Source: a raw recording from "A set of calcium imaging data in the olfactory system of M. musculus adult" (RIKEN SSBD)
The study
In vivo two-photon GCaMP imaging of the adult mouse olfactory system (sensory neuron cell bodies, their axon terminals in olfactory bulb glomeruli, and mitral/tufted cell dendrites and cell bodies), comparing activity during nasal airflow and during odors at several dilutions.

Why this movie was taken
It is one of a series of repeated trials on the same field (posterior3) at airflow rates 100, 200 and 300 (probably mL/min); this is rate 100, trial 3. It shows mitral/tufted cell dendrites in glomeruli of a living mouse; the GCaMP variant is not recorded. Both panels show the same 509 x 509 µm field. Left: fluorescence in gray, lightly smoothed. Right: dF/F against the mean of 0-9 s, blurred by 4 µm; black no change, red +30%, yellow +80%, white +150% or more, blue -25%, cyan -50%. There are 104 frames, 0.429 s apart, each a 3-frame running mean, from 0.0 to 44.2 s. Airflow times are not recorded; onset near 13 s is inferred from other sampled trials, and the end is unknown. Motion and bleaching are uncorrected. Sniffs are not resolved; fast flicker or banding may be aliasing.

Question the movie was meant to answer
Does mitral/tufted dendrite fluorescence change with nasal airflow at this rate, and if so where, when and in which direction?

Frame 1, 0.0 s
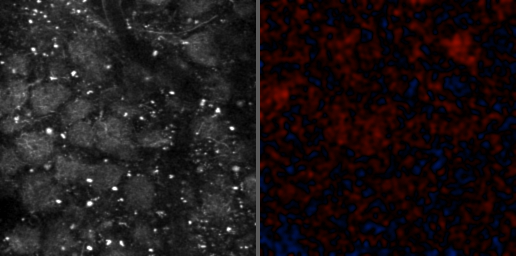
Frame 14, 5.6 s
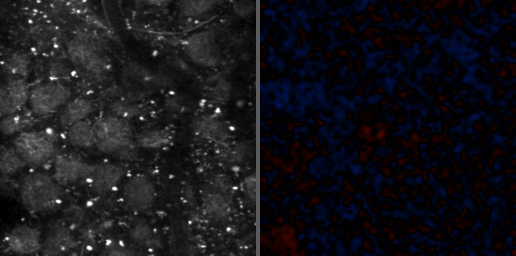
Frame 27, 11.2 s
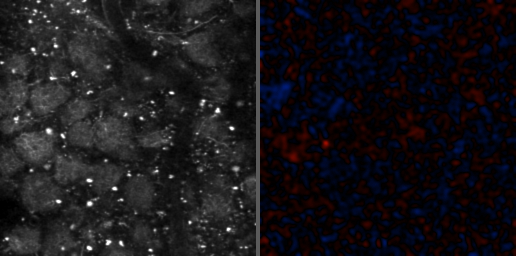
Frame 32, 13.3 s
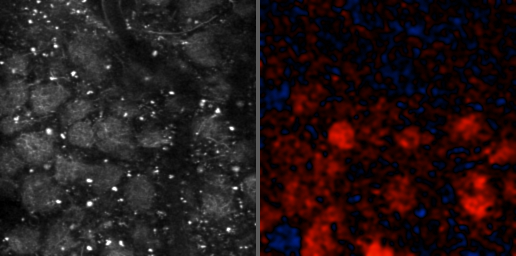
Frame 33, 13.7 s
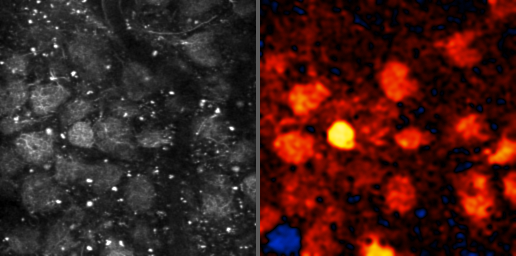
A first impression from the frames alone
Glomeruli that fluctuate most at rest are the ones suppressed during airflow, while the strongest airflow responders are quiet at rest. Seen: before airflow, the tufts of the large central glomerulus fill at 9.4-9.9 s, the small one between the active pair fills at 7.7-8.6 s, the lower lateral neighbour dips at 4.7 and 12.4 s, and the far-corner one alternates. All four fall below their mean during the presumed airflow period, hold a fairly steady low level, and (least clearly in the large central one) fluctuate again afterwards. The vessel-side and small round glomeruli show no clear resting transients but give the largest, long-lasting excitation. Dim resting fluorescence does not explain the quiet of the vessel-side one, since a dim glomerulus should have noisier dF/F. Inference: suppression may mean that constant flow removes or flattens the breathing-linked input that normally drives these glomeruli, rather than lateral inhibition spreading from active neighbours. The notes leave inhibition versus lost input unresolved, and this pairing gives a way to separate them.

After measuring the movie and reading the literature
Resting flicker barely predicts which glomeruli airflow suppresses
In one field of a mouse's olfactory bulb, each glomerulus has its own reproducible amount of spontaneous flicker that only weakly predicts which ones dim during airflow, but 13 of the 14 that dimmed also flickered less until afterwards.

Tests that cannot be run come first: breathing, axon-terminal and second-animal recordings are missing, so cause is untested, and everything here concerns one field.

The reader saw something real and generalised it too far. Tufts of individual glomeruli brighten and dim on their own before the air starts. The quoted events are at the stated times, and the order from restless to quiet is largely kept between trials (rho 0.57-0.81). All four named glomeruli are more restless than the two comparison ones in 5 of 6 movies.

The rule in the title does not survive all 27 outlined glomeruli: rho -0.30, p=0.13, or -0.10 without the reader's six. Other choices give p between 0.018 and 0.25, so a weak tendency may exist. Of 14 suppressed glomeruli, 8 are restless and 6 quiet. One of the most restless rises threefold at onset, and at 300 two of the four named are excited.

The reader's proposed follow-up does better. At rate 100, 13 of 14 suppressed glomeruli fluctuate less during airflow, against 3 of 9 that are neither suppressed nor tonically excited. The far-corner one keeps 17% of its fluctuation but 68% of its mean fluorescence. The loss grows with depth (rho 0.74, 23 glomeruli), is absent in a sham comparison of two resting windows (rho 0.02), and holds with an independent denominator (0.75) and when resting fluctuation is controlled (0.66). Choosing and testing in separate trials gives 0.39 to 0.71, with one of four splits at p=0.07; two of the five other movies are not significant alone. Averaging is the same in all windows and frames are not repeated or frozen, so averaging or excerpting is unlikely to produce it; indicator nonlinearity could.

This does not show that flow removes breathing-linked drive. No shared rhythm links restless glomeruli, down to roughly 30% of variance; a weaker or averaged-out rhythm could hide. Lateral inhibition and falling sensory drive would both stop spontaneous activity, so the pairing does not separate them.

My reading (inferred, about 60%) is that suppression silences private ongoing activity. The nearest paper, PMC13116878, already describes stable glomerulus-specific basal activity that permits decreases; PMC8059884 and PMC6597857 make the result expected. PMC3578271 saw neuropil transients only with deep breaths, which cuts against private activity. What may be new is the graded loss of fluctuation. The probable source, Iwata and colleagues 2017, could not be opened. Outlines were hand drawn and stimulus timing is inferred.

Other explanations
1. Airflow removes breathing-linked input (reader), about 15%. For: flattening in suppressed glomeruli. Against: no shared rhythm among ten mostly restless glomeruli (lagged |r| 0.453 within vs 0.447 across trials), no common spectral peak. Limit: injected shared rhythm is detected at 30% of variance, not at 20%; the 2.3 Hz scan with a 3-frame mean could average breathing away. Breathing and terminal recordings, the decisive tests, cannot be run; whether nasal breathing occurred at rest is not recorded.
2. Lateral or feed-forward inhibition as the route, about 35%. For: three of four named show excitation then undershoot. Not tested.
3. Sensory drive falling below baseline as the route, about 35%. For: published parallel fall of glutamate and calcium under odor. Not measured here.
4. Artefact, about 15% for the quieting, under 5% for the fluctuations. Jitter <0.5 px, drift <1 px; no near-duplicate frames in six movies; pixel-level frame differences persist in the far-corner glomerulus while it is quiet (5.6 vs 11.3), so it is not a frozen image. Indicator nonlinearity remains open.
5. Selection of striking examples as the reason for the general rule, about 75%: rho -0.10 without the named six.
The figures are not exclusive.

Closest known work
Nearest: PMC13116878 (opened in passages): stable glomerulus-specific basal activity with calcium fluctuations, reduced by nostril plugging; says basal activity permits graded decreases. Left as new: fluctuation falling with depth of airflow suppression, in one field, not found in the passages read.
PMC8059884 (opened in passages): mitral/tufted calcium suppression nearly always accompanied by lower glutamate; spontaneous transients match in both. Odors; no variance analysis in passages read.
PMC6597857 (opened in passages): clean-air inhalation suppresses some tufted cells, and detecting suppression depends on baseline activity. Single cells, not glomeruli.
PMC3166066 (opened in passages): in rat, bulb spontaneous activity and its breathing synchrony survive olfactory nerve block.
PMC3578271 (opened in passages): inhibited juxtaglomerular cells have background firing; ON and INHIBITED cells overlap in background rate, like the failed rule here. It also saw no spontaneous transients in glomerular neuropil except with deep breaths, which differs from this movie and favours a breathing rival.
PMC8397902 (abstract only): odor raises mitral spiking variability, the opposite direction, not specific to suppressed units.

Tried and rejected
General restlessness-suppression rule: weak, window dependent. Restlessness predicting onset response: none. Shared breathing or aliased rhythm: none above null, limit set by injection. Motion, shot noise, stereotyped responses, background offset. Sham resting windows, independent denominator, noise-floor subtraction (rho 0.73), partial on resting fluctuation, split trials, frozen or repeated frames: none removed the quieting, though one split weakened it to p=0.07. Under a plain quadratic detrend without removing shared responses, the test of all 23 not tonically excited glomeruli together was not significant (p=0.10). A last literature search was refused.

